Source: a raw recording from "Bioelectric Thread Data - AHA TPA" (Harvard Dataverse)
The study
Fibrin threads seeded with human iPSC-derived cardiomyocytes (WTC-GCaMP6f line) are being developed to carry excitation between pieces of heart tissue. The collection maps threads in culture, threads joining engineered tissues, and sutures in a perfused rat heart.

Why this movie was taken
It is one of repeated, non-independent trials on one preparation, unpaced or paced at different rates: two linear engineered heart tissues (upright bars) bridged by a thread (crossbar), day 2 of coupling. Here the mould was rotated to stimulate the tissue not paced in earlier trials, inferred to be now at left. Trigger: 1.5 Hz, 12 pulses, first at 0.29 s, then every 0.667 s (last about 7.6 s); a pulse does not imply a response. Left panel: raw fluorescence of voltage dye di-4-ANEPPS (per data dictionary). Right: -dF/F, 0-5%, black-purple-orange-pale yellow, bright = depolarised, against a running 2 s resting baseline, lightly smoothed, damped in dim areas. 409 frames of 20 ms, each averaged from 1 ms frames, 0-8.18 s, whole recording; scale unknown. Motion is uncorrected and use of a contraction blocker unrecorded: edge or texture flicker may be movement, and glow beside tissue scattered light.

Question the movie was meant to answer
When one tissue is paced, where and when does the signal change in each tissue and the thread, and how does it relate to the pulses?

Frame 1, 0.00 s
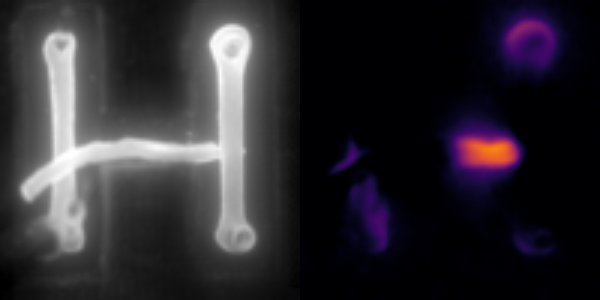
Two engineered heart tissues, each anchored at both ends, are bridged by a fibrin thread seeded with human iPSC-derived cardiomyocytes. In working cardiac tissue, sodium and calcium currents depolarise each cell, and gap junctions pass current to its neighbours, so excitation spreads as a wave; potassium currents then restore rest. The thread can relay a beat only if its own myocytes are excitable and electrically joined to each tissue, and two days may or may not suffice for those junctions to form. Pacing the tissue inferred to be on the left tests whether excitation enters the thread and reaches the far tissue.

No logged pulse has yet been delivered, but excitation is already present: di-4-ANEPPS reports strong depolarisation in roughly the last third of the thread, up to the right tissue, while the upper left and right shafts stay near baseline. This activity is therefore not evoked by the logged train. It could be a spontaneous beat of thread myocytes, or a wave arriving from the left tissue with recovered cells behind it; one frame cannot say. Weaker signal at the right tissue's anchored ends, in the lower left tissue and where the thread crosses that tissue could be residual depolarisation, an early upstroke or movement.

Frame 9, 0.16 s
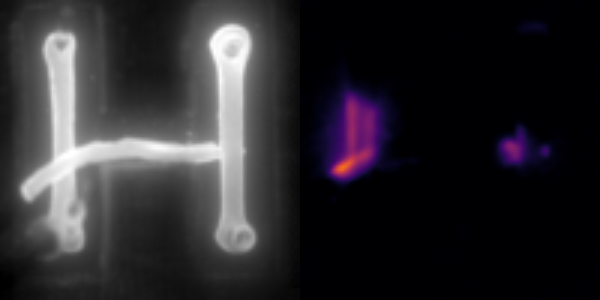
The thread's beat is ending at the right tissue as its myocytes repolarise, presumably as potassium currents outlast the calcium current. Depolarisation shrinks toward the junction, leaving only a weak patch there and a spot on the thread's tip just beyond. Cells that fire first often recover first, so this order suggests the beat travelled rightward, but differences in action-potential duration would look the same. The right tissue's shaft stays near baseline, so there is no visible sign yet that the beat entered it.

Meanwhile a new excitation spreads in the left tissue, still before the first pulse at 0.29 s. The shaft just above the thread crossing depolarises by about 0.07 s and the front then climbs, while the lower left tissue, depolarised at 0.00 s, has returned to rest. The weak patch at the crossing was therefore rising, not residual. An advancing front marks propagation; contraction may add to the signal along edges, but does not explain the order. With the intervening thread almost dark, this interval does not show excitation passing between the two sites.

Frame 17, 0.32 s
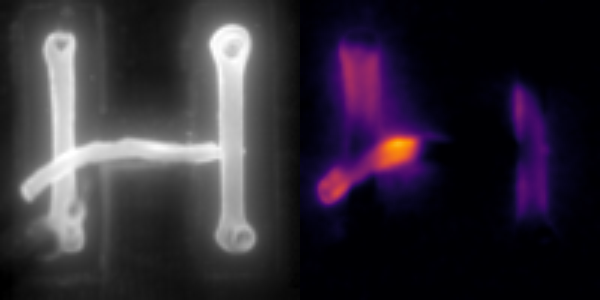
Excitation is spreading outward from where the thread meets the left tissue. One front climbs the tissue's upper shaft almost to its anchored end, while others run along the thread to its free end and toward mid-thread. Behind them the myocytes repolarise, leaving the shaft just above the crossing nearly dark, as expected of a propagating wave with a recovering tail. The fronts cover only about a quarter of the tissue's length in 160 ms, which suggests weak coupling or low excitability. The tissue below the crossing stays near rest; it was depolarised at the start of the recording, so it may simply be between beats.

The right tissue now depolarises weakly, up and down from the junction. This follows the thread's earlier beat, so that beat probably did enter, although edge movement may add signal.

Both responses began before the 0.29 s pulse, so it did not start them; no separate new site of excitation has appeared by 0.32 s.

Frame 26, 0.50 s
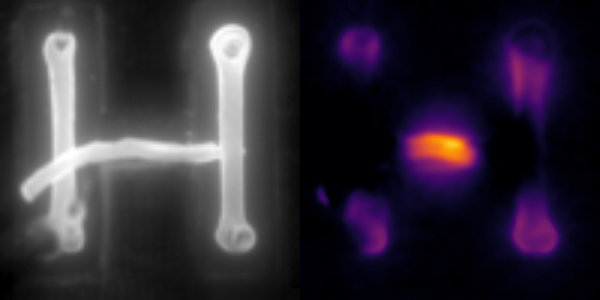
The thread is conducting a beat away from the left tissue: its depolarised band has moved through mid-thread toward the right tissue, advancing about a quarter of the thread's length in 180 ms. As cells ahead fire, those behind repolarise, and the thread at the left crossing is now at rest, so local current probably recruits each next group of myocytes. This beat has not yet reached the right junction.

The right tissue is finishing the previous beat. Excitation has split toward both anchors, reaching the lower one, while the junction recovers first, which strengthens the case that the thread passed that beat on. The left tissue's upper end and the thread's free tip are also recovering.

The lower left tissue depolarises near its anchor from about 0.4 s, spreading upward and separate from the crossing. The 0.29 s pulse may have triggered this late, but a similar patch preceded any logged pulse, so a spontaneous focus or recirculating excitation remains possible.

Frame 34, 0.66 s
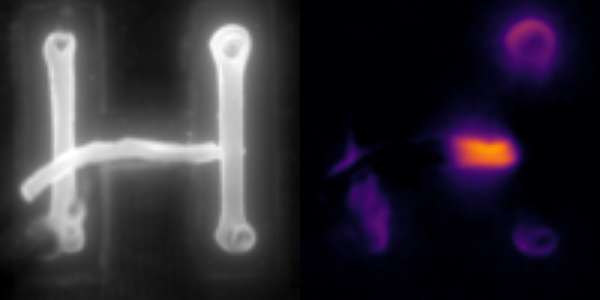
The thread is delivering a second beat to the right tissue. Its depolarised band has advanced another quarter of the thread's length in 160 ms, and the front now reaches the near edge of the junction while the myocytes behind repolarise. The right shaft has not yet answered. In that tissue, the preceding beat is running out: excitation has moved from the upper shaft into its anchor, and the lower anchor has nearly recovered.

In the left tissue, depolarisation has climbed from the lower anchor toward the crossing. Weak signal then appears at the thread's edge and, by 0.64 s, in the shaft just above. The lower tissue is therefore probably starting the next beat there, though edge movement may contribute.

Both tissues and the thread have now returned almost exactly to their state at 0.00 s, so the system is cycling about every 0.66 s, close to the 0.667 s pacing interval although it was already cycling before the first logged pulse. The thread activity at 0.00 s was thus most likely an earlier left-to-right wave rather than a beat arising in the thread.

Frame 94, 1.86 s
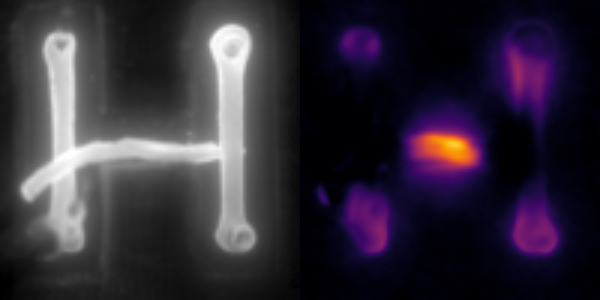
The linked tissues have settled into a stable one-to-one relay. Each beat appears near the left tissue's lower anchor and climbs to the thread crossing. There it fires the upper shaft and the thread, splitting toward the free tip and mid-thread. By 1.86 s one thread wave nears the right tissue while that tissue's previous response, begun at the junction around 1.52 s, recedes toward both anchors. Every thread wave seen reaching the junction is followed by a right-tissue response, which strengthens the case for working coupling at both contacts, though conduction is slow.

The left tissue's pattern repeats every 0.67 s, matching 1.5 Hz pacing. The lower-left tissue rises roughly 0.1-0.15 s after the 1.62 s pulse, consistent with capture there. But the same rhythm, in the same phase, preceded the first logged pulse. Most simply, pacing was already running before recording. A focus with a matching rate is less likely, since this preparation, mapped earlier without stimuli, beat irregularly every 1.2-3.0 s, but capture is not proven by this movie.

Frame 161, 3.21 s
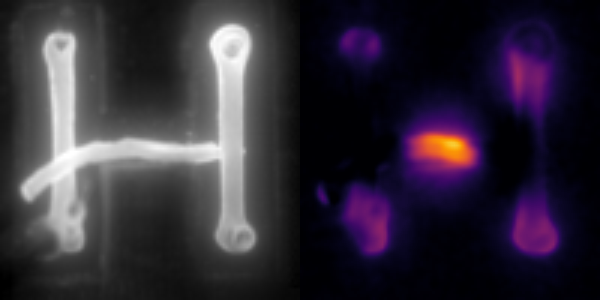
The relay is still one-to-one: two further cycles return both tissues and the thread to nearly the same state, with no dropped beat. The left tissue repeats every 0.67 s, but each thread wave starts about 0.01 s later behind it than the last, so the match is not quite perfect. The lower-left tissue again rises 0.1-0.2 s after the 2.96 s pulse, which fits capture but still cannot exclude a focus of matching rate.

The left contact is slow. The upper shaft fires first, by about 2.71 s, and the thread clearly depolarises only around 2.89 s. Such a delay probably reflects sparse gap junctions, or a small group of myocytes struggling to charge a larger one.

From the lower-left start, a beat needs roughly 1.1 s to enter the right tissue, longer than one cycle, so two beats are usually in transit. The right tissue starts responding at 2.89 s, before the 2.96 s pulse and just as the previous thread wave ends at the junction. Its response is therefore better explained by delayed relay than by direct stimulation.

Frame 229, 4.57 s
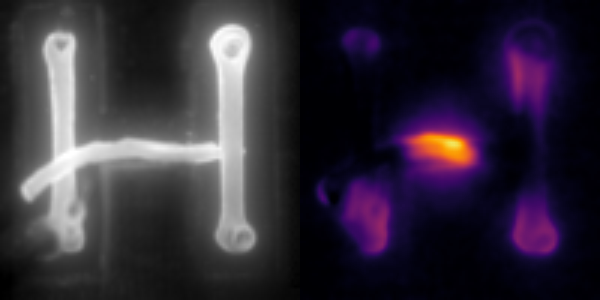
The relay stays one-to-one, but the left contact is visibly tiring. The left tissue keeps its 0.67 s beat, while the lag from its upper shaft to the thread just beyond the crossing has crept from about 0.14 s at the start to 0.20 s now. Beyond the contact nothing slows: each wave still crosses the thread in the same time. Two cycles on, the lower-left tissue is rising again after the 4.29 s pulse, the thread is carrying its band through the middle, and the right tissue's previous response is receding toward both anchors. That response has slipped by about 0.06 s against the pulses since the first cycle, in step with the thread, which again favours relay over direct stimulation.

The right contact is slow as well. The thread wave's front reaches the junction by about 4.07 s, but the right shaft is still quiet at 4.15 s and lights only by 4.25 s, as the thread's end finishes repolarising. Between contacts, the thread's front travels at roughly the speed of those in the tissues. Delay is therefore probably concentrated at the two interfaces, where few gap junctions may be charging a larger cell mass.

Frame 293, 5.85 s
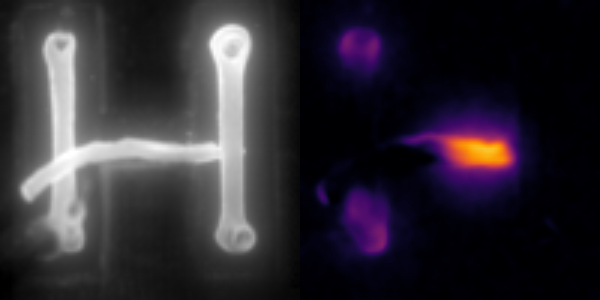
The relay has dropped a beat. The left tissue keeps its rhythm: its upper shaft fires on time at about 4.74 s, and its lower end is depolarised again by 5.19 s and 5.85 s after successive pulses. Yet the thread does not answer near 4.95 s. Both its free tip and the segment just inside the crossing stay at rest, so the block lies at the left contact or in the few thread myocytes on it. The right tissue finishes its previous response, then stays silent from about 5.6 s to 5.85 s, when its next was due. Its silence after the 5.62 s pulse strengthens the case that it depends on the thread.

The next beat passes easily. Upper shaft and thread at the crossing depolarise almost together at 5.43 s, the lag to the thread beyond falls from about 0.20 s to 0.08 s, and the wave runs about a quarter faster, now nearing the right junction. Growing lag, failure, then faster passage is the Wenckebach pattern. In rabbit hearts it likewise develops from a growing step delay between atrium and atrioventricular node [PMC10154624]. Here the rested thread probably regained sodium-channel availability.

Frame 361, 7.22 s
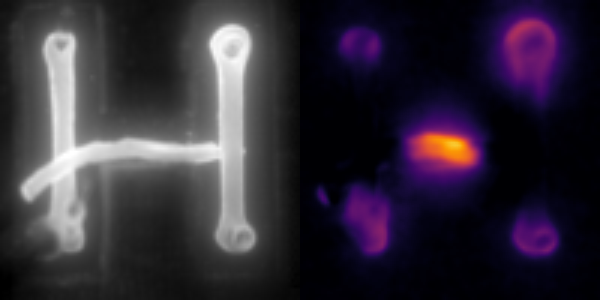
The relay has resumed one-to-one after its dropped beat, but its delays are growing again. The left tissue keeps time, with its lower end depolarised at the expected phase. By contrast, the thread wave needed until about 6.64 s to reach its 5.85 s position, roughly 0.12 s late for the 0.667 s rhythm. The next wave, at 7.22 s, slips only another 0.04 s or so. A large increment followed by a smaller one is typical of Wenckebach conduction, and strengthens that reading.

Of the first slip, about half arises at the left contact and half within the thread, which slows back toward its usual speed. At the contact the upper shaft is clearly firing by 6.80 s, the thread only by 6.90 s, after firing almost together at 5.43 s. The myocytes have probably lost the extra recovery the pause gave them, leaving fewer sodium channels available.

The right tissue inherits the delay, and its own contact adds a little more. It begins responding around 6.8-6.9 s, as the thread's end repolarises, so both its anchors are still depolarised at 7.22 s, whereas one cycle earlier they had nearly recovered. No second dropped beat is visible yet.

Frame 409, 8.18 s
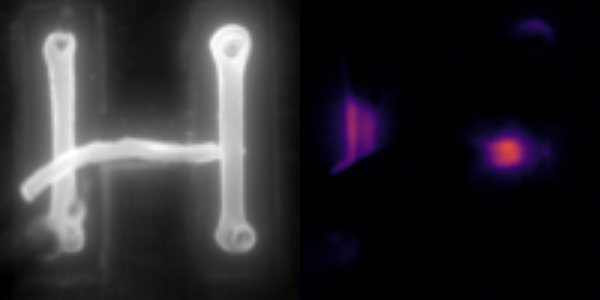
The relay finishes the recording still one-to-one, with its timing close to the limit. The left upper shaft fires by 7.52 s and the thread clearly by 7.60 s, and that wave has nearly run out at the right junction by 8.18 s. Mid-thread it arrived about 0.03 s later than the 0.667 s rhythm predicts, so the lag is still creeping up; at the left contact it is back to about 0.20 s, the value just before the dropped beat. This fits Wenckebach conduction, but no second dropped beat is seen.

The right tissue began answering the preceding wave by 7.60 s, just before the last pulse at 7.62 s, which again favours relay over direct stimulation. Excitation then split toward both anchors, which have almost recovered.

After that pulse the lower-left tissue depolarised, and the upper shaft is now firing without the thread. Recording stops before this beat can cross or fail, and before continued beating without pulses could test for an independent focus. Faint signal beside the lower-left anchor before the last pulse rises with the thread's free tip, and nothing appeared there when the thread dropped its beat, so it is probably movement or scattered light rather than early excitation.

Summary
Two engineered heart tissues beat as a chain joined by a myocyte-bearing thread. Each beat appears in the lower left tissue, climbs to the thread crossing, and fires the upper shaft and the thread. The thread's myocytes depolarise and repolarise in sequence, carrying excitation toward the free tip and across to the right tissue, where it splits toward both anchors. Local current through gap junctions probably drives this. The whole trip takes roughly 1.1 s, so successive beats overlap (0.50 s, 1.86 s).

The chain was already active at 0.00 s, before any logged pulse. Mid-thread beats came about every 0.67-0.68 s from 0.61 s to 4.65 s, each starting slightly later behind the left tissue. The beat due near 5.33 s was missing there, although the left tissue kept its rhythm, and the right tissue then missed a response around 5.6-5.85 s. The thread fired again at mid-thread at about 5.8 s, then after intervals of roughly 0.76, 0.71 and 0.70 s. At 8.18 s the upper left shaft is firing without the thread.

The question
Mostly answered. Where and when are clear: the lower left tissue rises about 0.1-0.2 s after every pulse, then the upper shaft, the thread and finally the right tissue, beginning at the junction (0.50, 1.86 s). The right tissue's dependence on the thread is well supported. It slipped about 0.06 s against the pulses over seven beats, in step with the thread, lost a response after the thread lost a beat (5.85 s), despite continuing pulses, and can begin responding just before a pulse (2.89, 7.60 s).

Capture of the lower left tissue is likely but not proven by this recording. The lower left tissue follows the pulses at a nearly fixed delay, but the same cycle, in the same phase, was running before 0.29 s, and recording stops before the tissue could be seen without pacing. Three repeat trials also start already beating in nearly this phase, and an earlier unpaced recording of the preparation shows irregular beats every 1.2-3.0 s. Pacing was therefore probably running beforehand.

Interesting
1. The left contact behaves like Wenckebach block: its lag grew from about 0.14 to 0.20 s, one beat dropped, the next crossed quickly at 5.43 s, and the lag was back near 0.20 s at the end. Thread on both sides of the crossing stayed at rest at the drop, placing the block at the contact or in the thread cells on it. A growing step delay at the entrance to the rabbit atrioventricular node does the same [PMC10154624]. One drop occurred here; three non-independent repeats each dropped one or two, so the pattern is fairly sure. The contact may recover too slowly for 1.5 Hz. Test: longer trains at several rates, with finer mapping of the contact.

2. Both contacts delay excitation, while the thread conducts at roughly tissue speed. Its speed held steady while the left lag grew, then rose about a quarter after the pause and fell back. At the right junction the shaft lights only as the thread's end repolarises (4.07-4.25 s). A few junctions may be charging a large cell mass. Moderately sure. Test: connexin-43 staining, later coupling days, or pacing from the right.

3. The left tissue's rhythm preceded the logged train in phase with it. Earlier pacing is the simplest explanation; a focus or re-entry of exactly matching rate is unlikely. Moderate certainty. Test: record before and after pacing, and shift the pulse timing.

